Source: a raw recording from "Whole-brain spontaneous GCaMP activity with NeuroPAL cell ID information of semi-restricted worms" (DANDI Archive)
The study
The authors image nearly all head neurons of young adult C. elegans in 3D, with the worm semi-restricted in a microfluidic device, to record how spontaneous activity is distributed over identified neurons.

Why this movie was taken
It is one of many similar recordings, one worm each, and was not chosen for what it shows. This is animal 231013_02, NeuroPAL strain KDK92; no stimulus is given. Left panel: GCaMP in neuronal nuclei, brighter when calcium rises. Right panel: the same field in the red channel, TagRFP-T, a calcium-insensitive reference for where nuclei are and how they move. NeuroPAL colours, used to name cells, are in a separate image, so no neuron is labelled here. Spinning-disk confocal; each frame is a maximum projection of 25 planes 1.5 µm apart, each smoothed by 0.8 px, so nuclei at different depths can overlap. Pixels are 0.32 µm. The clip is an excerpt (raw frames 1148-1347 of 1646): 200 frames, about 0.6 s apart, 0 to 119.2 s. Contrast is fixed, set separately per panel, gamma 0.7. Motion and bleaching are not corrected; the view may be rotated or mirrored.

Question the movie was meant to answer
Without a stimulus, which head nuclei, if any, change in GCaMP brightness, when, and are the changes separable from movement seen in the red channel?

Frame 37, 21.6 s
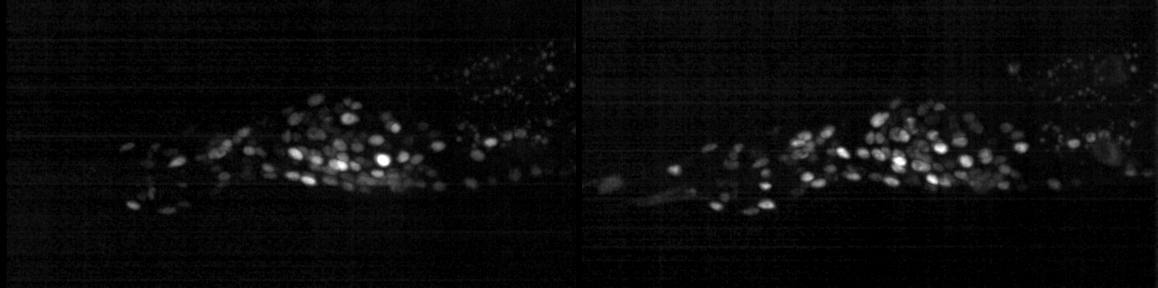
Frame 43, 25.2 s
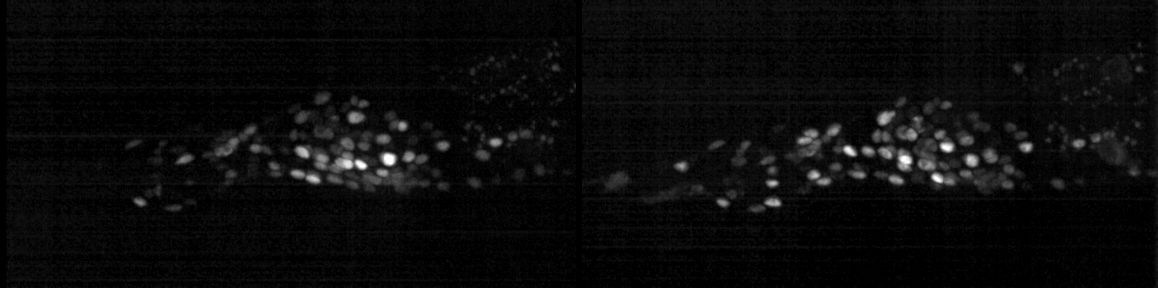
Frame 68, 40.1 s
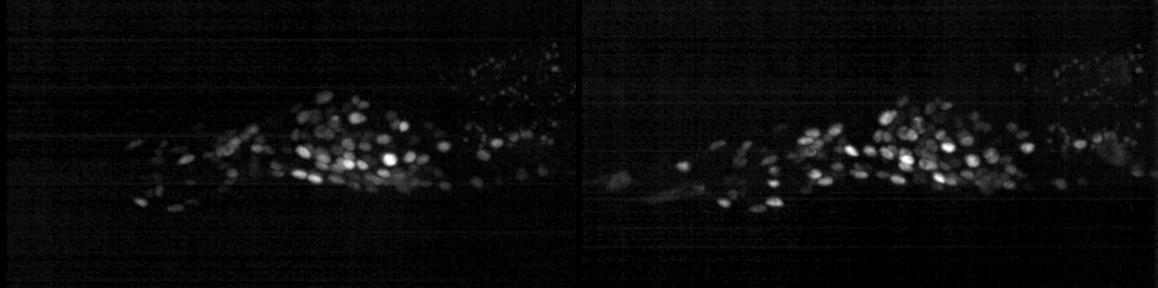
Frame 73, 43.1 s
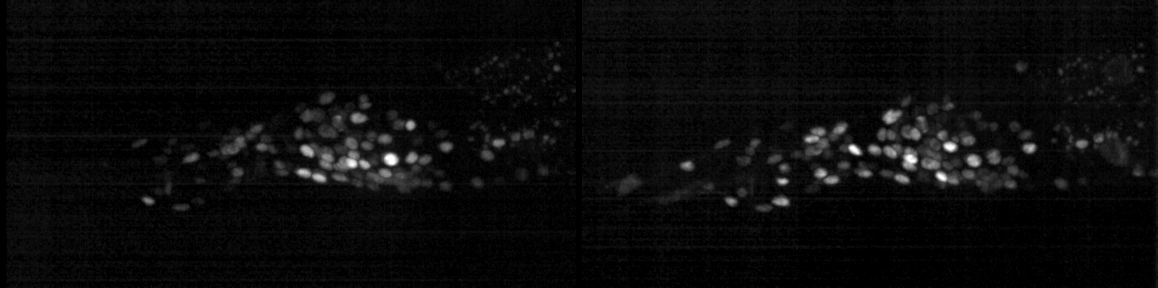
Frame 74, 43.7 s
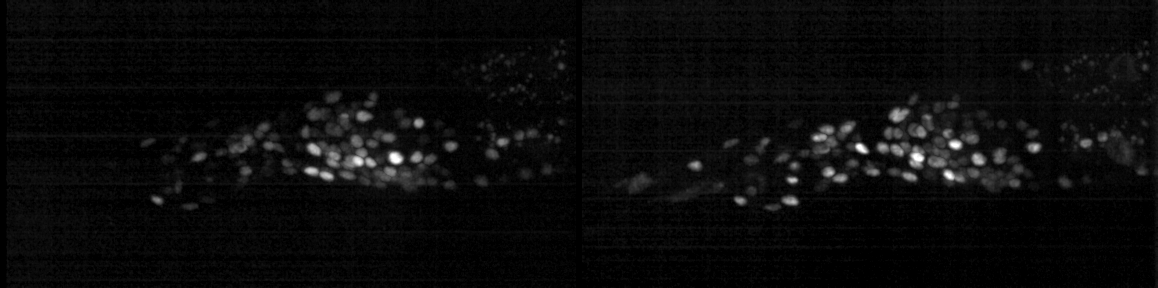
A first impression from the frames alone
The same neuron gives a transient of about 10-15 s after one retraction and a plateau of more than 70 s after the next. Seen: GCaMP starts up about 1 s after the abrupt pull at 21.6 s, peaks at 26-30 s and falls to a moderate level by 40 s. It restarts with the 42.5-46 s retraction, reaches the display ceiling by about 49 s and stays the brightest or among the brightest nuclei to 119 s, through still spells, advances and a third shortening. TagRFP-T does not follow. Inference: slow GCaMP clearance cannot explain the plateau, because the same cell decayed after the first event. The cell or its circuit appears able either to relax or to latch, and the second event had wider recruitment and loss of the opposing group. Removal of inhibition from the formerly brightest cell is one possible switch. Long-lasting reversal-type states are known in restrained worms, so the unusual part is the two outcomes in one cell 22 s apart.

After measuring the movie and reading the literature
One worm neuron: brief burst, then lasting plateau
In one unstimulated worm, one head neuron brightened for about 13 seconds after one body retraction and for at least 74 seconds after the next; unequal bouts like this fit the known forward/backward brain switch, but the cell was not named and the cause was not tested.

First, what could not be tested: the cell has no name, the 3D data and the other 1446 frames were not available, and two events cannot show whether durations fall into two classes. Cause and mechanism are therefore inference.

What is seen concerns one nucleus in one worm. After registration on the red channel, it rises within about a second or two of a 4 µm retraction at 21.6 s, stays above half-level for 12.6 s, and falls with a time constant of 5-7 s. It rises again with a larger retraction at 42.5-46 s and stays above half-level for the remaining 74 s. Red varies between 22 and 29 units while green nearly triples, and increment patterns on unsaturated frames coincide to within a pixel across the two events.

Projection, clipping and excerpting matter. The maximum projection could merge a left and a right homologue. The display ceiling flattens the plateau until about 80 s, though unsaturated pixels also show it, sagging slightly. The excerpt cuts off an earlier, smaller event and the end of the plateau, so 74 s is a lower bound. None of these readily produces the fall after event 1 or the later persistence.

Around this cell, four of five initially active neurons fall 16-37% in event 1 and regain about a third to a half; the fifth is clipped. All decline in event 2. ROIs 4 and 7 join only the second event. The count of brightening sites is roughly 12 against 6 after removing one tracking slip.

Several measurements go against a tidy switch. Recovery is incomplete, one cell falls throughout, and drift may contribute. The target moves about 2 s before the forward-like cells in event 2. ROI 4 declines while the target holds. Smaller shortenings evoke nothing, and the target stays high during an advance. The first reader was right that clearance cannot explain the plateau, but disinhibition by the formerly brightest cell is not needed for onset: the target reached the ceiling in event 1 with that cell still at its own.

Unequal bouts in one nucleus occur in 4 of 5 other movies, but the brief-then-long pattern with loss of the opposing group only in 1 of 5, other3. No homologue was identified.

The best reading is variable dwell time of the known forward/reverse switch, about 70%. The nearest paper opened, PMC4798983, describes reciprocally inhibiting command groups with exponential dwell times; PMC8570696 reports sustained AVA epochs. What remains is one more example, with a hint that recruitment differs between short and long bouts.

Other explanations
1. Disinhibition by the formerly brightest cell triggers the target (first reader), about 8%. For: that cell falls from the ceiling to 33 after event 2. Against: in event 1 the target reaches the ceiling while that cell still reads about 131-133; in event 2 the target rises from index about 70 and that cell leaves the ceiling at about 76-80. Clipping may hide earlier falls, so a role in maintenance is open.

2. Cell-intrinsic latch in the target, about 10%. For: the same cell relaxes once and holds once, and outlasts ROI 4. Against: other cells change too. Bimodality is untestable with two events, and bouts in other movies range from a few to 94 s with no evident gap, though in unmatched cells.

3. Mechanical or sensory drive by the retraction, about 6%. For: 2 of 2 onsets near retraction, the larger one with the longer bout. Against: the plateau outlasts the retraction by over 70 s.

4. Artefact (motion, focus, projection, clipping), about 5%. For: slight red co-rise, clipped peaks, possible homologue overlap. Against: near-superimposable increment maps, red range 22-29, plateau also in unsaturated pixels.

5. Slow indicator clearance, about 1%. Against: tau 5-7 s after event 1.

Within the main reading, termination by turn neurons such as SMD (PMC7014571) may explain the difference; SMD is not identified here, so this is untested.

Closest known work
Nearest: PMC4798983 (Roberts 2016; passages opened). Same: two-state, stochastic, reciprocally inhibiting command groups with exponential dwell times and stabilising self-connections, so brief and long bouts of one cell are expected. Differs: freely moving worms, dwell times from velocity rather than calcium; predicts forward units switch first, which event 2 does not clearly show.

PMC8570696 (Sordillo & Bargmann 2021; passages opened). Same: short and long reversals, RIM lengthens reversals, sustained AVA epochs in immobilised worms. Differs: named cells and perturbations; successive bouts not contrasted in the passages read.

PMC6624016 (Brennan & Proekt; passages opened). Same: backward dwell times in immobilised whole-brain data, lengthened by immobilisation; timing partly predictable from population phase.

PMC13661047 (passages opened). Same: restrained NeuroPAL worms, long-lasting anticorrelated AVA/RME activity.

PMC7014571 (Kaplan 2020; passages opened). Same: forward/reverse cycle persists in immobilised worms; SMD silencing lengthens reversals.

Left as new: only this worm's example, two unequal bouts of one unnamed nucleus 22 s apart with different co-recruitment. Kato 2015 and Gordus 2015 are known only as cited in these papers.

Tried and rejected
- Two different nuclei: not supported on unsaturated frames, not excluded without 3D data.
- Plateau as a series of transients: not supported at 0.6 s sampling.
- Motion or focus as the cause: red change too small.
- Opposing group lost only in event 2: wrong, it also dips in event 1.
- Full return to baseline between events: wrong, the target falls to 65 against 44-47.
- My own first count of brightening sites, 13 against 7, is not reliable: ROI 11 (62 -> 1) and neighbouring ROI 3 (1 -> 46) look like one nucleus slipping between two ROIs in event 2. Without both it is 12 against 6, and crowded ROIs (12, 16, 36) and the raised pre-event baseline in event 2 still make it approximate.
- Bimodality of durations: not testable.
- Background registration did not run; the other movies used half-resolution registration.

